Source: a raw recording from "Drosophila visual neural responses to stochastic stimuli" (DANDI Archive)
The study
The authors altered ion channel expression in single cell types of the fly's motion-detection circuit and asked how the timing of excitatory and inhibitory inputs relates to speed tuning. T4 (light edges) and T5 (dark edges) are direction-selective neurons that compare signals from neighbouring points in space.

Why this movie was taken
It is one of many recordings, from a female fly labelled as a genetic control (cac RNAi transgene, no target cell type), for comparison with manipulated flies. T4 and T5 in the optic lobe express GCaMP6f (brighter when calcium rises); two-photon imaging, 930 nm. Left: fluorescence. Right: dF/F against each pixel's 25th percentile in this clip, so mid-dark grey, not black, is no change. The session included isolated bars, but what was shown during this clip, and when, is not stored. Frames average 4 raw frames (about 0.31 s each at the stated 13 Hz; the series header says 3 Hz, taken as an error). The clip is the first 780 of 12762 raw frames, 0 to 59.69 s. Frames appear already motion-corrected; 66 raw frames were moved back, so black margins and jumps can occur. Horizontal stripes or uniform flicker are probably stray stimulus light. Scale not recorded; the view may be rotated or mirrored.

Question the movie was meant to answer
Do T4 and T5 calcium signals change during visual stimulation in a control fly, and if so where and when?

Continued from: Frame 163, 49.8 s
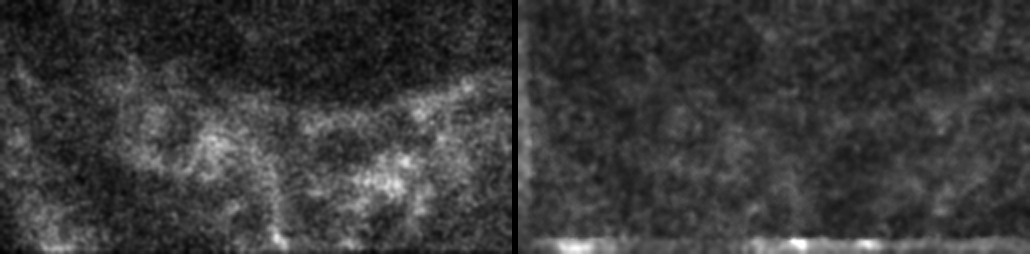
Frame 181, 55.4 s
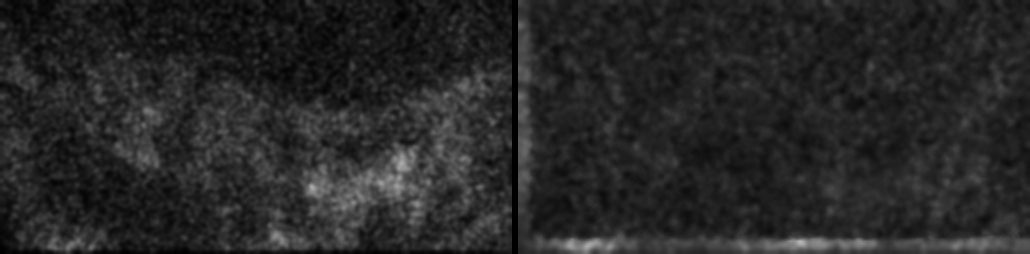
The T4/T5 neurites show a weak, slow activation and then settle gradually toward rest during these five and a half seconds. The near arm rises to about 95% dF/F at 51.4 s and stays raised to about 53.8 s, while the bundle and far-arm clump remain modestly elevated. The same combination of near arm, bundle and far-arm clump was prominent around 28 to 30 s, also a few seconds after a wave. This recurrence suggests a delayed response, or lingering calcium in particular cells, rather than chance movement.

The central clump falls steadily from about 50.2 s and is slightly below baseline by 55.4 s, and from 54 s the near arm and bundle fade too. The neuropil keeps its pattern through this decline, so focal drift need not be invoked, although some may occur. Label-poor tissue also darkens until about 54 s, as if the screen were dark, and the central and near-arm brightness approaches that of the quiet first seconds. Return to a low resting calcium level in darkness is therefore the simplest reading, and active inhibition cannot be inferred. No wave crosses the neuropil in this interval.

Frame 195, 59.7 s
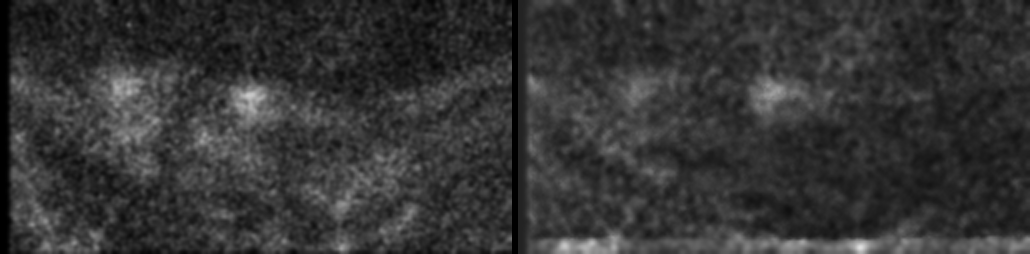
A group of T4/T5 neurites in the near arm shows a clear local calcium rise, followed by a second group on the border of the central clump. From 55.4 to 57.5 s the circuit stays quiet. The near arm then brightens from 57.8 s and reaches about 160% dF/F at 58.8 to 59.4 s, while the neuropil keeps its structure and the central clump beside it changes little. Movement is therefore an unlikely cause. The compact border spot beside the gap rises next, from 59.1 s, and is the strongest signal at 59.7 s (about 210%), as the near arm begins to fall.

Both groups also responded between 9.8 and 11.7 s, and label-poor tissue brightens again now as it did then. The scene has probably become brighter again and is driving the same cells. An edge passing from near arm to clump is possible, but the clip ends before that can be judged.

A patch in normally dim tissue outside the neuropil at 59.1 s fades by 59.7 s and may be movement. The far-arm clump also breaks up at 59.7 s, so the last frame is the least secure.

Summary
T4 and T5 neurons compare excitatory and inhibitory inputs from neighbouring points in space. In other work, T4 responds to moving light increments and T5 to decrements (PMC8371135), and their axons form four lobula plate layers, one per cardinal direction (PMC5047565). GCaMP6f reports the resulting calcium entry. Here calcium swept four times along the labelled neuropil, each time in about 2 s: from the near arm through the central clump to the far arm at 11.7 to 13.5 s and 24.0 to 25.8 s, then the opposite way at 33.5 to 35.4 s and 46.2 to 48.0 s. Stray light in label-poor tissue rose around the first and third waves and fell around the second and fourth, so light and dark edges probably alternated. Other activity included a broad response from 8.6 s as the scene brightened, repeated far-arm field-edge rises, slow weak activation after the dark waves, and a near-arm then border rise from 57.8 s. Brief loss or distortion of structure, probably from movement, occurred at 12.6, 17.5, 22.8 to 23.1, 37.5 to 37.8 and 49.2 s. The waves cannot be explained by it.

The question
Yes. T4/T5 calcium changes strongly and locally, in an order expected from edges crossing retinotopic space. The best frames are 46.5 to 47.4 s: the far-arm border rises above 300% dF/F and falls by more than half as neurites beside the gap take over. The 33.8 to 34.8 s frames show the same order, and 24.0 to 25.8 s the reverse. Waves at these times, with the same reversal, are also seen in two other control flies, and matching waves, clearer in some than in others, appear in three manipulated flies. This points to a shared stimulus programme rather than spontaneous activity or movement. The stimulus itself is not stored, so its direction, speed and contrast in visual space remain inferred. Speed tuning and the effect of the manipulations cannot be judged from this clip.

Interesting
1. Opposite waves used partly different strata. In the two far-to-near waves the border strip rose about 1.6 times as much as the deeper strip; in the two near-to-far waves the deeper strip rose about 1.6 to 2 times as much. These could be lobula plate layers for opposite directions. Confidence is moderate for the difference and low for layer identity. Averaging many repeats and adding an anatomical stack would test this.

2. The far-arm field-edge group brightened at 17.8, 20.3 and 23.4 s without an accompanying wave. This could be local or spontaneous input. Confidence is moderate for the 20.3 s rise and lower for the others, which follow blurred frames. Recording in darkness and mapping these cells' receptive fields would separate the two.

3. Large losses at the image margin came during or near several waves, yet at 33.5 to 36.9 s the visible neurites stayed close to their usual places. Travelling brightness may have misled the motion correction, so a missing margin is not itself evidence of brain movement. Confidence is moderate. A calcium-insensitive red label would test this and reveal the true movements.

